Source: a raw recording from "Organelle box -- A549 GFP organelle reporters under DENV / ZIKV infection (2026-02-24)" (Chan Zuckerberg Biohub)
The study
Live A549 human lung adenocarcinoma cells, each well carrying one GFP-tagged organelle marker, are imaged in 3D every 6 h on a spinning-disk confocal in uninfected control, Dengue virus and Zika virus wells.

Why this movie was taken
It is one of 9 Zika-condition fields (well D1) with the MAP4 marker; 8 Dengue-condition and 18 uninfected fields were filmed with the same marker for comparison. It was not chosen for what it shows and may be uneventful. Left panel: GFP-MAP4, a microtubule marker, as a maximum projection that may not span the full cell depth, shown reduced in size with gamma 0.7; the brightest parts can saturate. Right panel: label-free phase of the same field, one plane. Scale 0.352 µm per pixel. There are only 4 frames, at 0, 6, 12 and 18 h after the first frame; filming began a few hours after virus was added, exact time and dose not given. No channel reports which cells are infected. Cells can move, divide or detach unseen between frames. Bleaching, drift and focus are uncorrected. Fields of one well may overlap and are not independent replicates.

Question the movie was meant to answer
Do the microtubule marker's pattern and the cells' shape, number or appearance change over 18 h in the Zika condition, and does any change differ from uninfected or Dengue wells?

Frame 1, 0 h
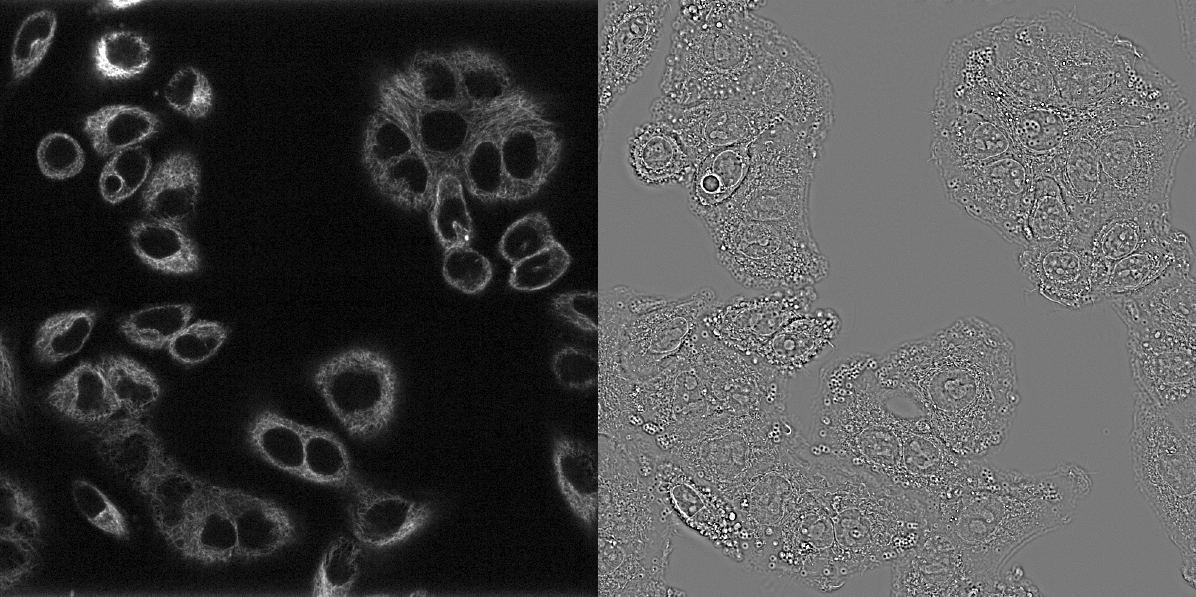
These A549 lung epithelial cells grow as flat islands, each cell organised by microtubules that carry vesicles, position organelles and, at division, build the spindle. GFP-MAP4 binds along the microtubule lattice, so it reports where polymer is dense but not how fast it turns over. Zika virus replicates in remodelled ER membranes. In infected cells, A549 included, microtubules gather into a cage around the viral factories, which in A549 cluster on one side of the nucleus at the microtubule-organizing centre (PMC8699624, PMC13288479); some Zika-infected cells also form large ER-derived vacuoles before dying (PMC6971992). The experiment asks whether anything similar develops here.

At this first time point, most cells hold an intact interphase network: fine MAP4 filaments mesh around nuclei that exclude the marker, and the large island has bundles running between its nuclei. I see no clear spindle. Phase shows cytoplasm spreading well beyond the MAP4 signal, so the thin cell margins are probably too dim or outside the projected depth, and perinuclear brightness alone is not a viral cage.

Two neighbours in the upper left island stand out. One is rounded but keeps an interphase nucleus inside a smooth microtubule shell, so it is probably poorly attached rather than mitotic. The other has a round MAP4-free compartment beside its nucleus, rimmed by microtubules about 7 µm across and smooth-edged in phase, which could be a vacuole or engulfed material. Neither identifies infection.

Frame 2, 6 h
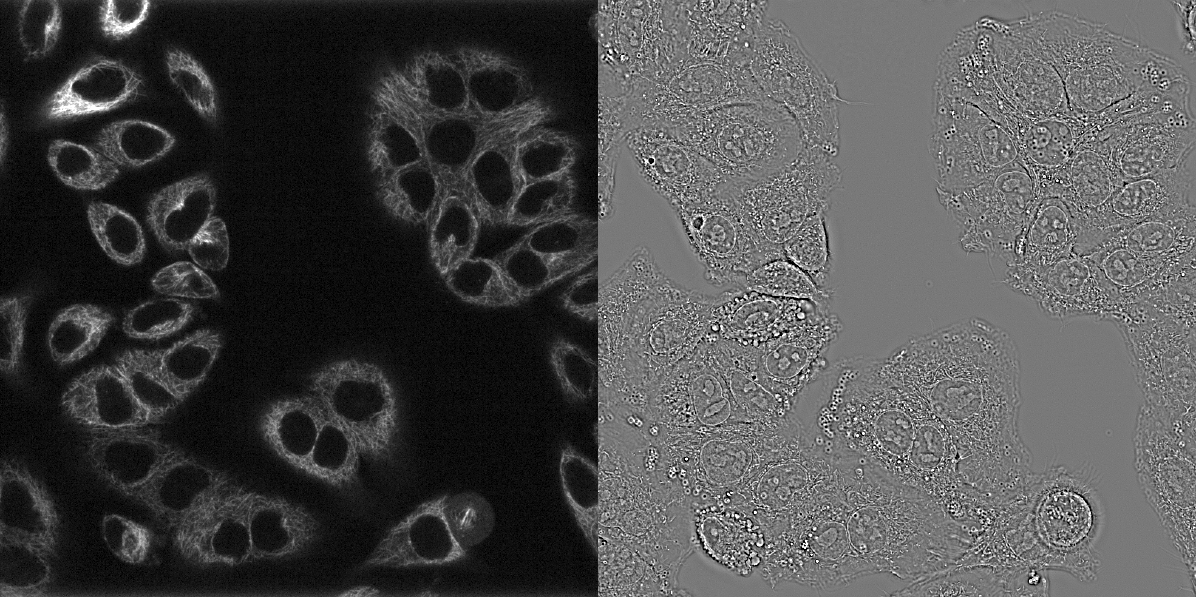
These cells are still dividing and spreading, with no shared shift toward rounding or microtubule collapse. At the edge of the lower island, a cell has entered mitosis. It has rounded up on what look like retraction fibres, its interphase network is gone, and MAP4 is diffuse apart from a short central set of fibres, probably the spindle. That means it could pass the G2/M transition, but not whether it is infected.

In the upper left island, two small, thick-edged neighbours with bundled microtubules are probably daughters re-spreading after a division missed between frames. The rounded cell is no longer there; it probably flattened, though it may have moved or detached. The large MAP4-free compartment is gone as well, but a cell close by, probably the same one, carries a dark inclusion about 3 µm wide against its nucleus. The compartment may therefore have shrunk, as a digested or emptying vacuole would, rather than vanished. Compact cells beside the large island have also spread into it.

Two cells focus MAP4 at a nuclear indentation, one in the upper left island and one at the lower tip of the large island, where the indentation was already present at 0 h. This fits an ordinary centrosome as well as an early viral cage. A few granular, vesicle-rich cells persist from 0 h.

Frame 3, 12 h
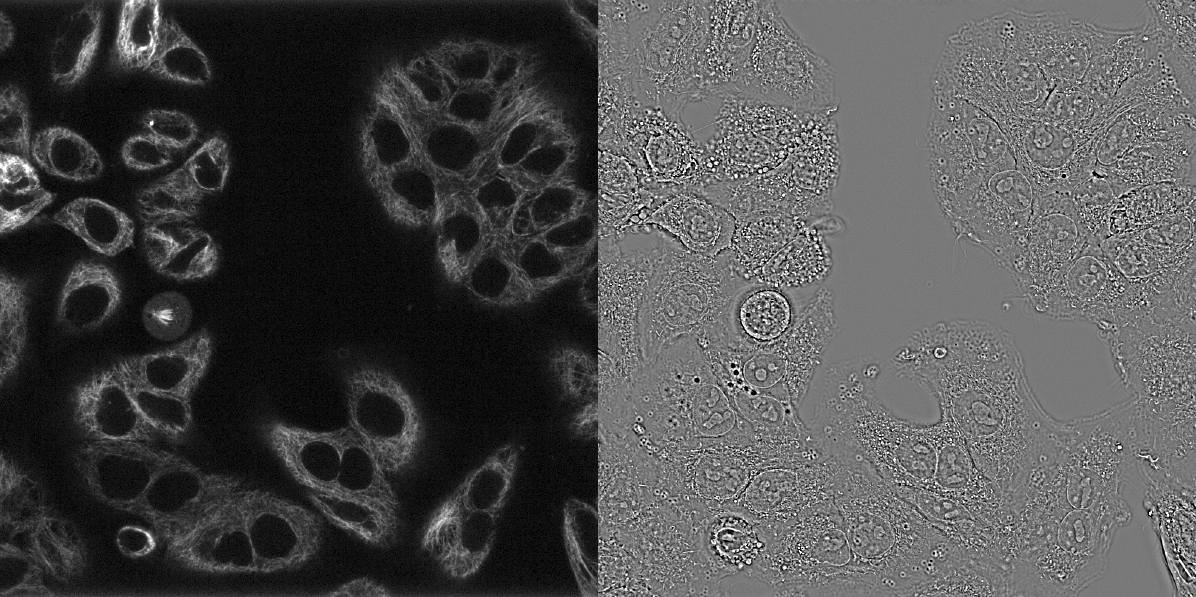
Division continues, but part of the upper left island now looks different. One cell there has rounded up, lost its interphase network and left MAP4 diffuse apart from a fan of fibres converging on one side. This is probably part of a mitotic spindle, with the other half out of view. The 6 h mitotic cell is gone; two adjacent interphase cells near its site are probably its daughters, implying completed division. The large island keeps a continuous network and looks more crowded, though one cell on its outer side has turned compact and granular, with small compartments ringed by MAP4. The indented nucleus with its MAP4 focus at the island's lower tip persists, now backed by a denser microtubule patch.

Above the new mitotic cell, several neighbours have become compact and vesicle-rich in phase. Their microtubules persist but bend around MAP4-poor spaces. These have granular content in phase, so many are probably nuclei rather than empty vacuoles; one is a narrow slit I cannot identify. A very bright cell nearby has looping bundles. Crowding, recent division or early injury could explain this; Zika is possible but untested. Below the mitotic cell, a cluster of dark round inclusions has appeared where only a speck or two was visible at 6 h, perhaps lipid droplets or vacuoles.

The granular cell at lower left has drawn its MAP4 into a ring about 10 µm across that hugs the nucleus, inside a granular body nearly twice as wide. It has no spindle, so this looks like contraction or early injury rather than mitosis.

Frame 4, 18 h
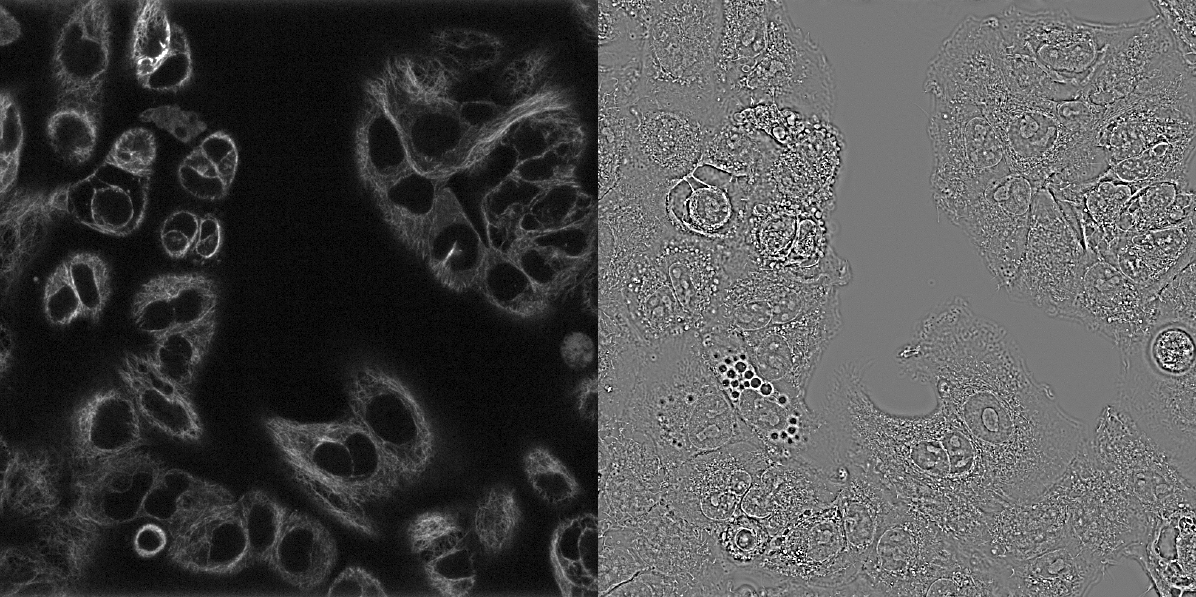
Cells in the upper left island are now contracting and vacuolating, and similar injury shows in other parts of the field. In the most extreme cell, clear spaces, smooth in phase and free of MAP4, surround a ringed round body and are crossed by thin strands. The body has nuclear texture, so it is probably the cell's own nucleus, though an engulfed cell is possible. A cell in the lower right corner has a similar clear, microtubule-rimmed compartment. Other upper-left cells confine their microtubules to thin cortical rims, septa and shells, but the spaces between hold granular material and may be nuclei. Nearby, a shrunken, irregular cell has only diffuse MAP4 and no spindle, so its microtubules have probably depolymerised as it deteriorates.

The large island is breaking up as a sheet. Cells on its outer side have compacted behind thick edges, clear MAP4-free gaps separate them from their neighbours, and heavy bundles arc along the boundary, as if tension were redistributed. Zika can swell the ER into vacuoles before death (PMC6971992), and infected A549 cultures begin to round at about 24 h (PMC9431523), so the change fits infection, but stress or engulfment could also cause it and infection is unmarked.

Networks persist in much of the lower island, where the dark inclusions have multiplied and grown to about 3 µm. The 12 h mitotic cell is gone, and paired nuclei near its site may be its daughters'. A newly rounded cell at the right edge has lumpy MAP4 without a visible spindle and is smaller than either mitotic cell seen earlier, so it is more likely dying or detaching than dividing.

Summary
A549 cells use microtubules to hold their shape, position organelles and build spindles; GFP-MAP4 shows where the polymer lies. At 0 h most cells had intact interphase meshes around their nuclei, although one held a round MAP4-free compartment. At 6 h only a small dark inclusion, perhaps its remnant, was left nearby, a cell at the edge of the lower island had entered mitosis, and a pair of probable daughters was re-spreading. At 12 h another cell showed a convergent fan of fibres, probably part of a spindle, while its neighbours above had become compact and vesicle-rich, and a granular cell had drawn its MAP4 into a ring around the nucleus. By 18 h at least one upper-left cell and one in the lower right corner held clear, MAP4-free compartments, other upper-left cells had microtubules confined to rims and septa, and a shrunken cell there had only diffuse MAP4, suggesting lost polymer. In the large island, outer cells compacted and gaps opened beside thick bundles. Much of the lower island kept ordinary networks, so the change was patchy. It fits Zika-induced injury and vacuolation known from other work, but crowding, stress or engulfment could also produce it.

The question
The movie answers partly. The MAP4 pattern and phase appearance do change: networks are mostly intact at 0 and 6 h, locally bent at 12 h, and strongly displaced at 18 h in the upper left island, the outer half of the large island and a corner cell. Shape also changes, through compaction, rounding and two clear mitoses. I cannot report a reliable trend in cell number, because cells move across the field edges and divide or detach between frames.

Comparison fields suggest, without proving, a difference from uninfected wells. The share of cell area with coarse phase texture rose from 10 to 21% here between 0 and 18 h, and from 14 to 19% and 11 to 22% in two other Zika fields. It fell from 12 to 3% in one uninfected field, stayed near 5% in another, and stayed at 18% in one Dengue field. Clear phase-smooth compartments recur in one of those Zika fields at 18 h; I saw none in the two uninfected fields. Bright multi-compartment cells also occur in the Dengue field, already at 0 h, and a bright perinuclear ring and a small ringed inclusion each occur in uninfected cells, so no single shape is specific to Zika. All Zika fields come from one well, focus is uncorrected, and infected cells are unmarked.

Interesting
1. Compact or vacuolated cells cluster at 12 and 18 h. This could reflect local viral spread, crowding or shared ancestry; the ringed body at 18 h could also be one cell inside another, since other epithelial cultures form such cell-in-cell structures with the inner cell inside a large vacuole (PMC5624876). I am fairly sure of the clustering, unsure of its cause. Staining for viral envelope protein and dsRNA, with ER and membrane markers in 3D, would separate these.

2. Just below the 12 h mitotic cell, a cell or adjoining cells contain dark round inclusions in phase: a speck or two at 6 h, a small cluster at 12 h, and many more and larger ones at 18 h, where some coincide with holes in the MAP4 network. They may be lipid droplets, which Zika reduces in hepatoma cells (PMC9667116) but increases in neural cells (PMC9992922), or vacuoles. An uninfected field also shows a few. I am confident they are present and grow, not of their identity. BODIPY and LAMP1 labelling, compared across wells, would test this.

3. The granular cell at lower left, probably the same cell in all four frames, gathers its MAP4 into a ring around its nucleus that narrows from about 10 to 8.5 µm between 12 and 18 h. Its microtubules survive contraction, perhaps because they are stabilised; a viral cage is possible, but compact ringed cells also occur without virus. Confidence is moderate; acetylated tubulin, viral staining, a viability dye and faster imaging would help.

